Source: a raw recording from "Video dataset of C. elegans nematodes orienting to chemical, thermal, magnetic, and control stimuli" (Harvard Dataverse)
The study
The authors film groups of worms in chemical, thermal or magnetic gradients and in controls, tracking animal centroids to compare behavioural strategies.

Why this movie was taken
It is one of many assays, a no-stimulus control for the chemotaxis and thermotaxis experiments. Nominally 20-30 wild-type (N2) day-1 adults are placed in a droplet at the centre of a 10 cm square of agar; they can crawl away only once it is absorbed, at an unrecorded time. Single greyscale USB-microscope view, no fluorescent marker: worms are small bright curves that merge when clumped and may leave or re-enter view. Only the central ~36 mm is seen, roughly 56 µm/pixel (inferred). 360 frames, 5 s apart, 0 to 29 min 55 s (inferred from the preprint; no timestamps). Body undulations are not resolved. Blurred-background subtraction and 70% dimming of static background also dim worms that stay put for nearly the whole movie and leave dark halos around clumps. Fixed scratches, dark dots or crosses are taken to be plate features, reflections or pen marks of unknown meaning.

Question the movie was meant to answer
Without an applied stimulus, how are the worms distributed over time, and do their movements show any directional preference?

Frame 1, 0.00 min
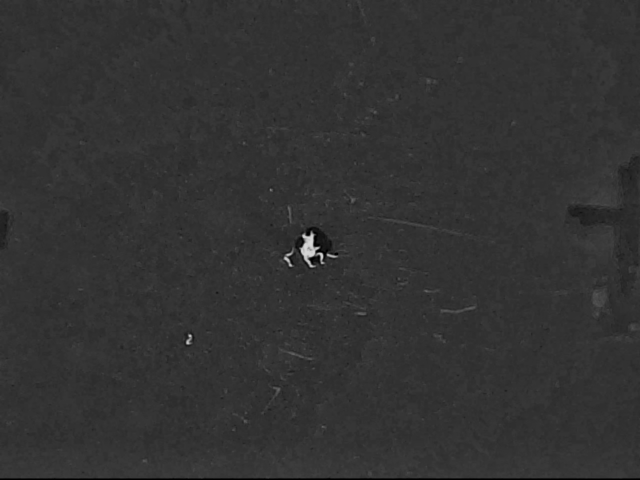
The system is a group of adult *C. elegans*, each about 1 mm long, choosing where to crawl on bare agar. Each worm crawls by passing dorsoventral bends along its body: motor neurons contract body-wall muscle on one side while inhibiting the other. From other work, amphid sensory neurons such as AWC, ASE and AFD report odour, salt and temperature to interneurons (AIY, AIB, AIA) that set how often forward runs are broken by reversals and sharp omega turns. Worms recently taken off food tend to turn often and search locally, then make longer runs, although only about half of individuals show that switch clearly (PMC12310198). With no imposed gradient, headings should show no shared bias, so this control tests for hidden ones.

Most visible worms are still together at the release site, in a merged mass that prevents counting. Several bodies project from its edge or lie curved just beside it, mainly on one side, so dispersal is probably starting; one frame cannot show their direction of travel. Residual liquid probably holds the rest by surface tension, since N2 adults are solitary rather than aggregating (PMC6522220). A lone, tightly bent worm lies roughly 8 mm away, about 40 s of straight crawling at 0.2 mm/s and longer with turns, so it either left earlier or was displaced during transfer.

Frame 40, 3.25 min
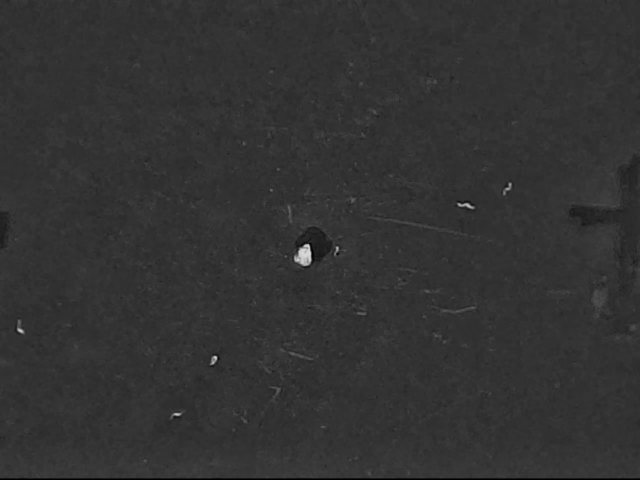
A few worms escape early, then the outflow nearly stalls while the rest stay trapped. Three more animals are out crawling within the first half minute, but only about five are free from 1.7 min onward. The mass keeps changing shape, so its worms are still active, yet it loses most of its projecting bodies and rounds up. Shrinking liquid with strong surface tension probably pulls them together; mutual contact may contribute. My suggestion that dispersal was starting was too strong, as the protruding bodies did not begin a general exodus. One worm stays at the edge of the site, bending without getting away.

Free worms behave unevenly. The lone animal, if the same one, shifts only 1-2 mm over the first 100 s, suggesting reversals and turns; another probably covers several millimetres per half minute, a sustained run. The tightly curled worm now is possibly in an omega turn. Free worms lie on opposite sides of the release site, too few to show a shared heading.

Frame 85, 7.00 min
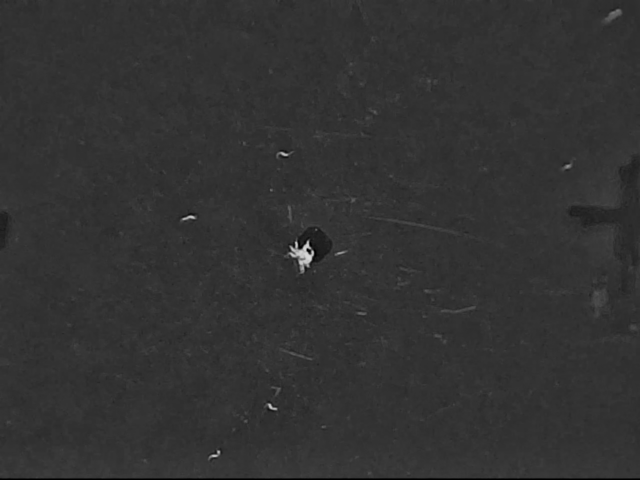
The trapped group is loosening, but escape remains slow. Worms repeatedly push out and draw back: one extends from the mass near 3.8 min, others lie loosely beside it at 5.2 and 5.8 min, it tightens again by 6.5 min, and now several bodies splay outward around a small gap. Thinning liquid probably lets body waves push against the agar while surface tension still holds other worms. Because earlier projections retracted, this splaying need not mean imminent release. The worm that had been bending at the edge never gets away: it straightens at about 4.3 min and then lies motionless on the site's flank, less than half a body length from where it had been. Stopping so abruptly could mean quiescence, injury or loss of traction.

About six worms remain free, so any releases are probably offset by departures or returns. The worm curled at 3.25 min has apparently uncurled and moved on by 3.8 min, supporting an omega turn; another coils at 6.2 min. Some worms near the site may be crawling inward, consistent with local search, while others approach the far corner. With swapped identities possible and worms on several sides, no shared heading is evident.

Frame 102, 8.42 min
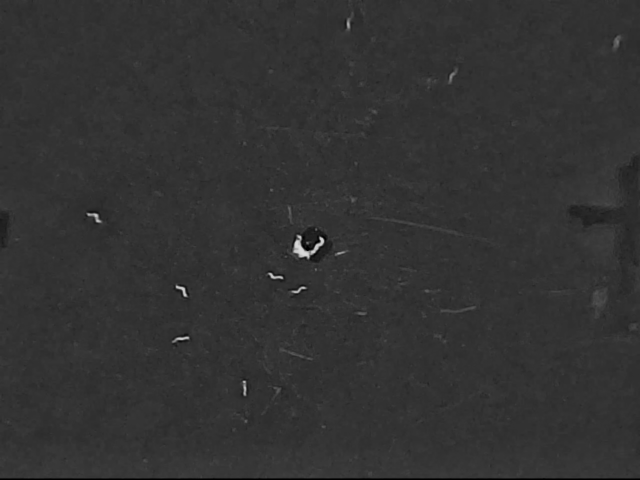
The release site finally gives up a small batch of worms. A thick body, probably two or three worms side by side, pulls off the mass by 7.5 min, crawls away at roughly 0.2 mm/s, splits in two by 7.8 min and separates into individuals by 8.2 min. The splaying at 7.0 min was thus followed by real release. Thinning liquid probably lets several worms gain traction at once. The remaining worms have re-formed into an arc, perhaps held along the rim of the last fluid, though processing halos prevent tracing that edge. The straight worm on the flank stays motionless.

About nine worms are now free. The batch left on the side where the mass sat, so its shared direction probably reflects exit geometry, and it does not hold together: one member turns round near 8.0 min, about 5 mm out, and crawls back, so at 8.42 min it lies beside the site next to a fresh escapee. Return to the site therefore begins within a minute of leaving, as local search would produce.

Free worms still alternate runs with reorientation: one balls up at 7.25 min and uncurls by 7.5 min, suggesting an omega turn, while another crawls steadily outward until 8.2 min, then backtracks about 1 mm.

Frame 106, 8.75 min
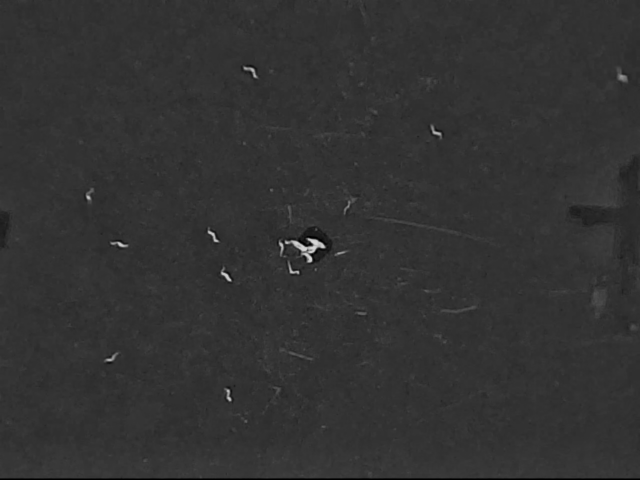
The arc of worms at the release site opens abruptly, but few of them get away. The worms hold their arc through 8.50 min, and within the next 5 s it collapses and bodies project on several sides. Such sudden rearrangement could follow thinning or local rupture of the liquid film, letting body waves grip the agar, or a coordinated struggle; the liquid itself is not visible. The number of bodies at the site barely falls: one projecting worm rejoins the mass, which briefly tightens at 8.67 min before its bodies string apart. Three worms now lie clear of it, one leaving on the side opposite the earlier batch, so exits are no longer one-sided.

About twelve worms are free. One sustains a run near 0.3 mm/s, and the recent escapees crawl at about 0.2 mm/s. Another backs up or turns, compacts at 8.67 min and leaves on a new heading, consistent with reorientation. Five runners move toward the same side of the plate; others head elsewhere, and 20 s is too short to separate bias from chance or exit geometry.

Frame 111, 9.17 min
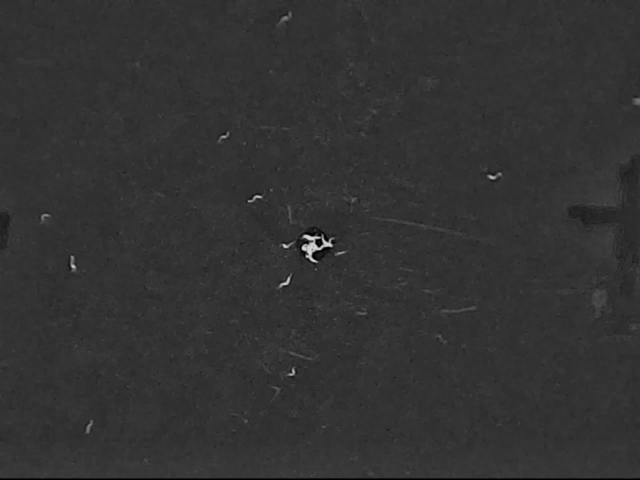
The release site is still holding worms: bodies repeatedly string out from the mass and then draw back together. Several lie separate beside it at 9.00 min, yet now most are looped together again, with two just outside. A worm a few millimetres off turns toward the site and apparently rejoins. Residual moisture probably persists there, though local search or mutual contact could also keep worms at the site.

Worms farther out run at about 0.2 mm/s and steer in two ways. One reverses for over 1 mm, curls at 9.08 min and leaves on a new heading, probably a reversal followed by an omega turn. The two recent escapees instead bend their runs gradually in the same rotational direction; others curve oppositely, so this may reflect small dorsoventral biases in body bending.

Two worms pass within about a body length and separate, showing no lasting attraction. The earlier shared heading has dissolved, favouring chance or exit geometry over sustained bias.

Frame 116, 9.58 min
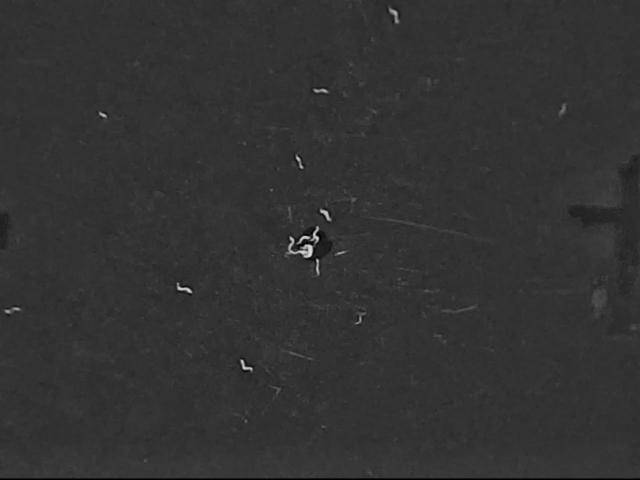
The release site is now shedding worms one at a time on several sides. Two slip off one side by 9.33 min: the first crawls straight away at roughly 0.2-0.3 mm/s, while the second swings round beside the site before following a similar route. By 9.58 min another body lies clear on the opposite side. The remaining knot has thinned enough to show single bodies in loops, suggesting weaker capillary hold. Traffic is still two-way: a worm a few millimetres off curls, turns and crawls back into contact with the mass, so local search or mutual contact probably contributes to its persistence.

One apparent single worm splits into two at 9.33 min, so it was probably a pair travelling together, and my earlier counts may be low. The two then diverge.

Most distant worms keep running at about 0.2 mm/s in shallow arcs of both rotational senses. Two exit the view and one enters, possibly one of the leavers. Headings point to all sides, with no shared bias.

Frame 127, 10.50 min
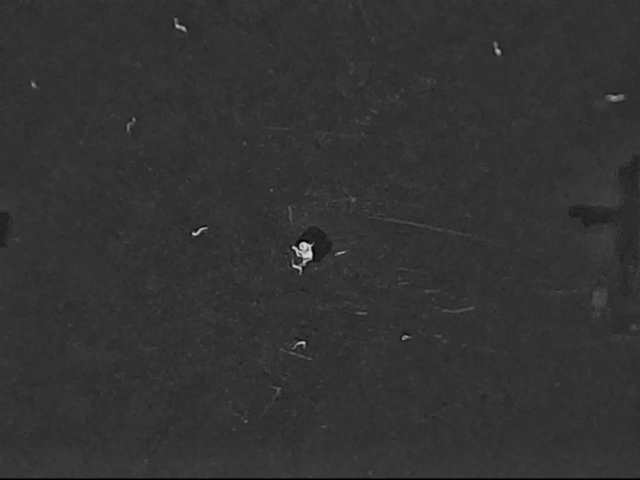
The population is still exchanging worms with the release site rather than emptying from it. One worm starts more than 10 mm away and, if tracked correctly, runs nearly straight back at about 0.3 mm/s, reaching the mass by 10.33 min. Meanwhile a worm beside the site leaves on another side. The knot splays, then tightens again by 10.50 min, so the weaker hold I inferred at 9.58 min was not lasting. Chance, moisture or worm-derived cues could explain the return.

Two recent escapees crawl outward 1-2 mm apart at about 0.3 mm/s; one has left view by the end. This may reflect a similar exit time and direction rather than following. Other worms search locally: one arcs toward the site, then backs up about 1 mm, while another curls at 10.17 min and stays within a few millimetres.

About eight worms are free. Several run toward the same side of the plate, including worms from different starting places, but too few and too briefly to establish a bias.

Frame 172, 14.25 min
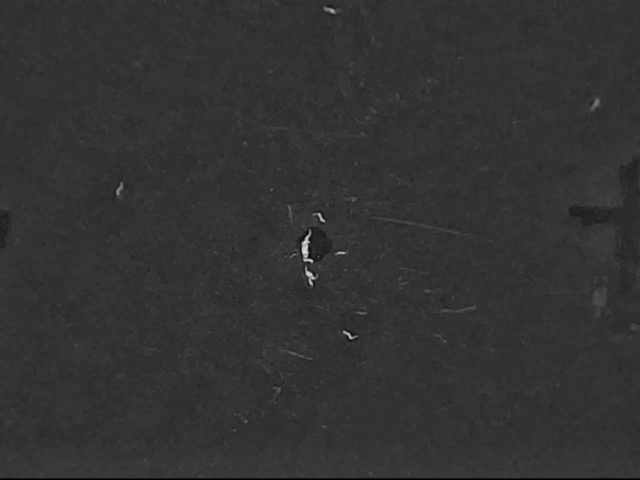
The remaining group at the release site has become a loose, mobile string of worms. Instead of rounding up, it sends a body outward at 11.75 min, stretches to about 3 mm at 12.33 min, realigns by 13.00 min and opens into branches at 13.67 min. By 14.25 min a narrow chain remains, with a small separate cluster and one worm just outside. Worms moving this freely are unlikely to be held by a single drop, so my emphasis on surface tension now looks too strong; thin moist patches, local search or mutual contact could explain why they stay. The straight worm on the flank does not join in: it pivots by about 10° once, near 12.3 min, as another body reaches it, and otherwise lies still.

Free worms number roughly six to ten, then about five plus the cluster at the end, as departures from view offset releases. Those that get clear can run far: one leaves the site near 12.2 min and travels about 16 mm, nearly straight, to the view's edge in 65 s, at roughly 0.24 mm/s. Another dwells a few millimetres from a plate edge mark, shifting only about 1 mm in nearly 4 min while reorienting. Free worms are often commoner on one side, but repeated counting of this dweller inflates that, so it does not establish a directional preference.

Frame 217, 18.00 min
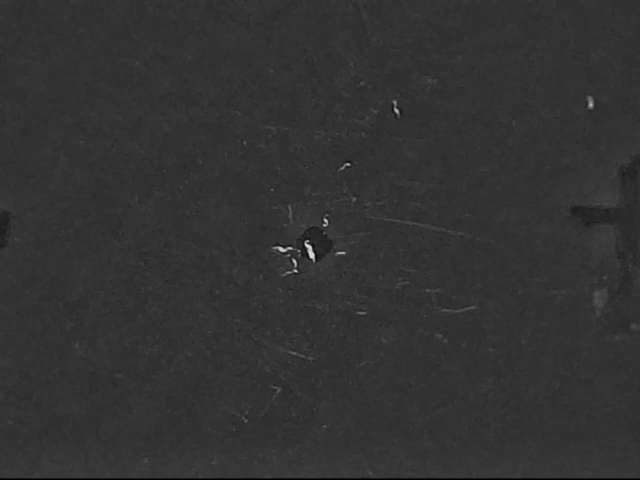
The group at the release site is breaking into smaller clusters that keep re-forming. Its worms string out by 15.50 min, loop into two separate strands by 16.17 min, cross as a Y at 17.34 min, and now lie as one compact band with several bodies linked beside it. Such rapid rearrangement suggests active crawling with repeated contact, possibly across moist patches, and weakens the idea of one drop holding them.

The surrounding agar nearly empties, because runners reach the view's edges faster than the site replaces them: by 16.75 min only the edge dweller, still within about 1 mm, is visible far from the site. One worm runs outward to the view's edge, and another probably comes within a few millimetres and curls, though whether it joins or leaves again is unclear. By 18.00 min two worms lie outward on the same side, fresh leavers that separated from the group after 17.5 min at roughly 0.1-0.2 mm/s, too few to show bias.

The straight body on the site's flank still does not move. It is the worm that was bending there until about 4.3 min, so it is an inactive animal rather than a plate mark; whether it is quiescent, injured or dead cannot yet be told.

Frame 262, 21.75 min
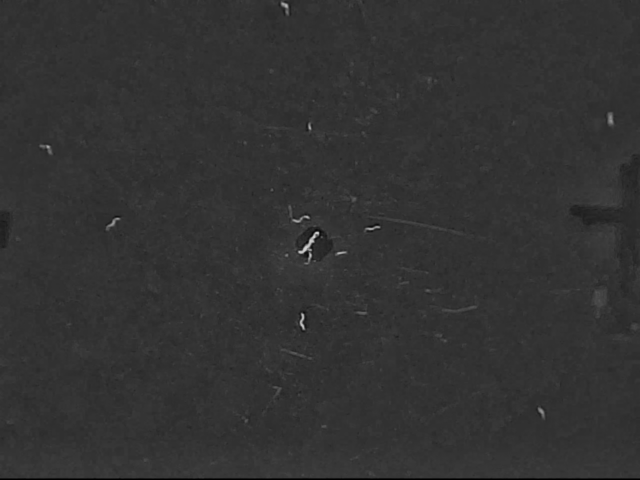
The group at the release site has shed roughly a third of its bodies since 17 min, and then holds about steady as worms leave it and others return. The side clusters are gone by 20.50 min. The remaining worms still cross, branch and realign, but by 21.75 min they form a short forked chain, probably only a few animals, with one worm curving just outside. Continued escape after so much crawling in place fits drying patches, or a shift from local search to longer runs; the movie cannot separate these.

Free worms rise from about three to five at 18.00 min to roughly eight to eleven by 20.50 min, so the emptiness at 16.75 min was temporary. Leavers are only part of this: two worms crawl in from the view's edge at about 18.1 min. Another enters near 20.2 min and runs about 13 mm back to the site within 65 s, at roughly 0.2 mm/s. Chance, or odours and moisture at the site, could bring it there. Free worms occupy all sides of the site, weakening the hint of a favoured side.

The edge dweller holds its place until 20.50 min, then shifts about 1.5 mm, so it is still capable of crawling. The inactive flank worm remains fixed and straight.

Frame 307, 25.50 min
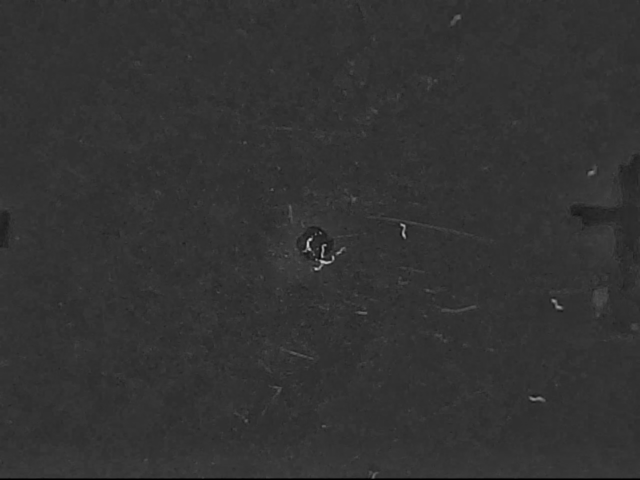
The site group comes apart into single worms, although traffic around it is still two-way. Its chain splits into two strands by 22.34 min, and by 23.00 min worms lie around the site rather than in one mass. Several bodies crowd one side at 23.67 min; by 24.25 min a small knot remains, with two worms strung out beyond it, leaving by a similar route. The rest arc together at 24.84 min, then separate into perhaps four or five worms, some touching. One of these hardly travels: from about 22.3 min a single worm keeps the same place and nearly the same posture inside the site while others crawl over or past it. The looser contact fits drying patches or waning local search, but worms near the site may also be returners.

The flank worm revives. After lying straight since about 4.3 min, it starts to bend near 22.0 min and keeps tilting and bending on the spot, so its stillness was reversible and it was neither dead nor a plate mark. That pattern suits quiescence or exhaustion better than lethal injury. The edge dweller also changes state: it crawls off after about 22.4 min, ending a stay of some 12 min.

Distant worms thin to about two at 23.00 min, then return to about six. At the last two views all lie on the half bearing the cross-shaped edge mark. With clustered exits and few independent worms, this is only a hint of directional preference.

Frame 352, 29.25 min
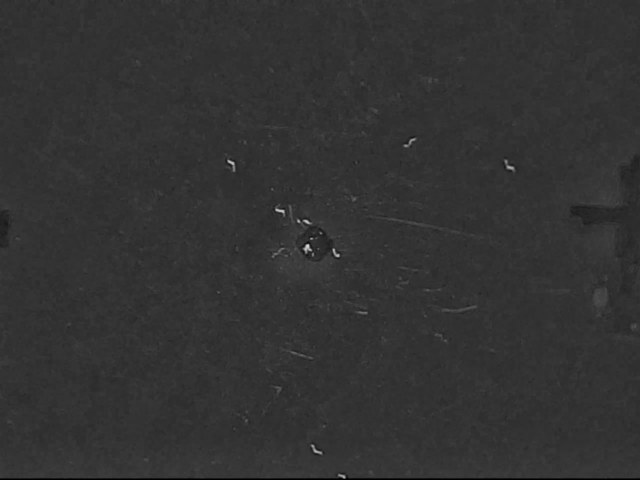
The site group is now down to a single sluggish worm inside the site, with others loosely around it. Passing worms touch it and crawl on; at 26.75 min it lies beside one such neighbour, and once alone it keeps a C shape that barely changes from 27.34 to 28.00 min. It has held this place since about 22.3 min, and only near 28.7 min does it curl more tightly, still without leaving. That is calmer than the earlier writhing and could be quiescence, fatigue or residual moisture. The flank worm becomes more active: it curls at 27.3-27.7 min, crawls about 0.3 mm toward the site by 28.0 min, then pivots and bends there. Its movement is returning gradually, but it still travels little.

Worms still appear on changing sides of the site, probably both leavers and returners. One, if correctly matched, runs about 14 mm outward at roughly 0.2 mm/s between 26.17 and 27.34 min, typical of a long forward run.

Distant worms no longer favour the cross-mark half: several lie on the opposite half by 28.67 min, then five spread over three sides. The earlier hint was transient, so no sustained directional preference is visible, though few worms are independent and exits from view go uncounted.

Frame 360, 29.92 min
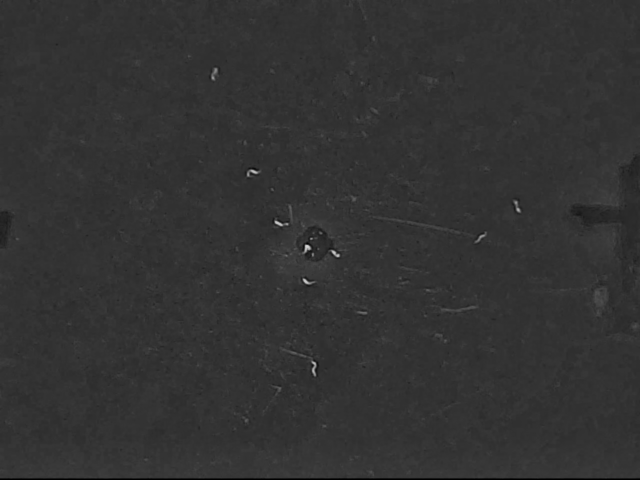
The worms end the movie mixing long runs with sharp turns, in no common direction. Near the site, one worm curls to 29.34 min and arcs outward. Two others ball up at 29.84 min and open toward a new heading by the end, probably omega turns of local search. Farther out, one compacts twice within about 1 mm before leaving at roughly 0.2 mm/s. Another steers without stopping, approaching the site and then arcing away, probably by graded head bending. One worm runs inward from the view's edge at about 0.15 mm/s, while another heads outward, so traffic stays two-way.

The knot, now probably one or two worms, changes shape but stays in the site, and the flank worm still only pivots. What holds them, whether moisture, contact or low drive, remains open.

About five distant worms lie on several sides. This fits undirected dispersal, but most of the 20-30 animals are unaccounted for, so a weak bias cannot be excluded.

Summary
Worms crawl by passing alternating body bends backward; from other work, sensory neurons and interneurons set how often reversals and omega turns interrupt forward runs. With no imposed gradient, dispersal here depends on escape from the release site and on each worm's mix of runs and turns. At 0.00 min most visible worms form one mass, probably held by residual liquid. A few escape early, then outflow stalls. A small batch leaves by 7.5-8.4 min, though one of its members soon turns back; the remaining arc breaks up near 8.75 min, but the worms regroup. From 9.58 min they leave on several sides while others return. By 14.25 min the group is a loose, writhing string, so one drop no longer explains its persistence; moist patches, contact or local search could. The surrounding agar nearly empties at 16.75 min and refills by 20.50 min, partly with worms re-entering the view. The string falls into loose worms near 25 min; one worm that has kept its place since about 22.3 min remains in the site at 29.92 min. Distant worms run at about 0.1-0.3 mm/s, with curls and reversals between runs.

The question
The movie answers this partly. The worms go from one clump (0.00 min) to a sparse scatter around a shrinking central group (8.42, 10.50, 21.75 min), ending on several sides of the site (29.92 min). I see no sustained directional preference: shared headings at 8.75 min dissolved by 9.17 min, and the one-sided distribution near 25 min had faded by 29.25 min. Pooled over the movie, 153 half-minute run headings nearly cancel (mean vector length 0.05), and worms cross out through all four sides of the view (15, 12, 10 and 8 crossings). Traffic is two-way, with about 29 outward and 11 inward crossings of a 6 mm ring around the site. In other work, single worms off food often hold a course for tens of minutes, yet different worms show no common direction (PMC3818405). The brief biases here probably reflect exit geometry, batch release or chance. A weak bias cannot be excluded, because few worms are independent, release is staggered, returners are counted more than once, and most of the nominal 20-30 animals are not visible outside the clump or have left view.

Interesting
1. One worm beside the site bends there until about 4.3 min, lies straight and almost motionless for nearly 18 min, bends again from about 22 min and by 28 min has crawled about 0.3 mm. Its place is continuous throughout, so identity is nearly certain, and the stillness was reversible, so it was alive. Exhaustion, recoverable injury, poor traction or stress-induced sleep, which depends on the ALA and RIS neurons (PMC12308320), could explain it; confidence in cause is low. A second worm stays put inside the site from about 22.3 min. Test with higher magnification, gentle touch and ALA- or RIS-defective mutants.

2. Worms linger at and re-enter the site long after release begins, once by running about 13 mm straight back (20.2-21.2 min). Two other controls also keep many worms at the site to the end, so lingering is not peculiar to this plate. Persistence is clear, attraction uncertain. Moisture, transferred odours, ascarosides or contact could contribute. Test with worm-free control drops, worm-conditioned drops, drier agar and *daf-22* worms.

3. A worm enters the view at about 9.8 min and dwells a few millimetres from a plate edge mark, staying within about 2 mm from 10.5 min until it crawls off near 22.5 min, reorienting all the while. It can be followed frame to frame, so identity is fairly secure. Dwelling on food traces or surface texture, or a low drive to run, could explain it; confidence in cause is low. Test with clean, unmarked plates and individual tracking.

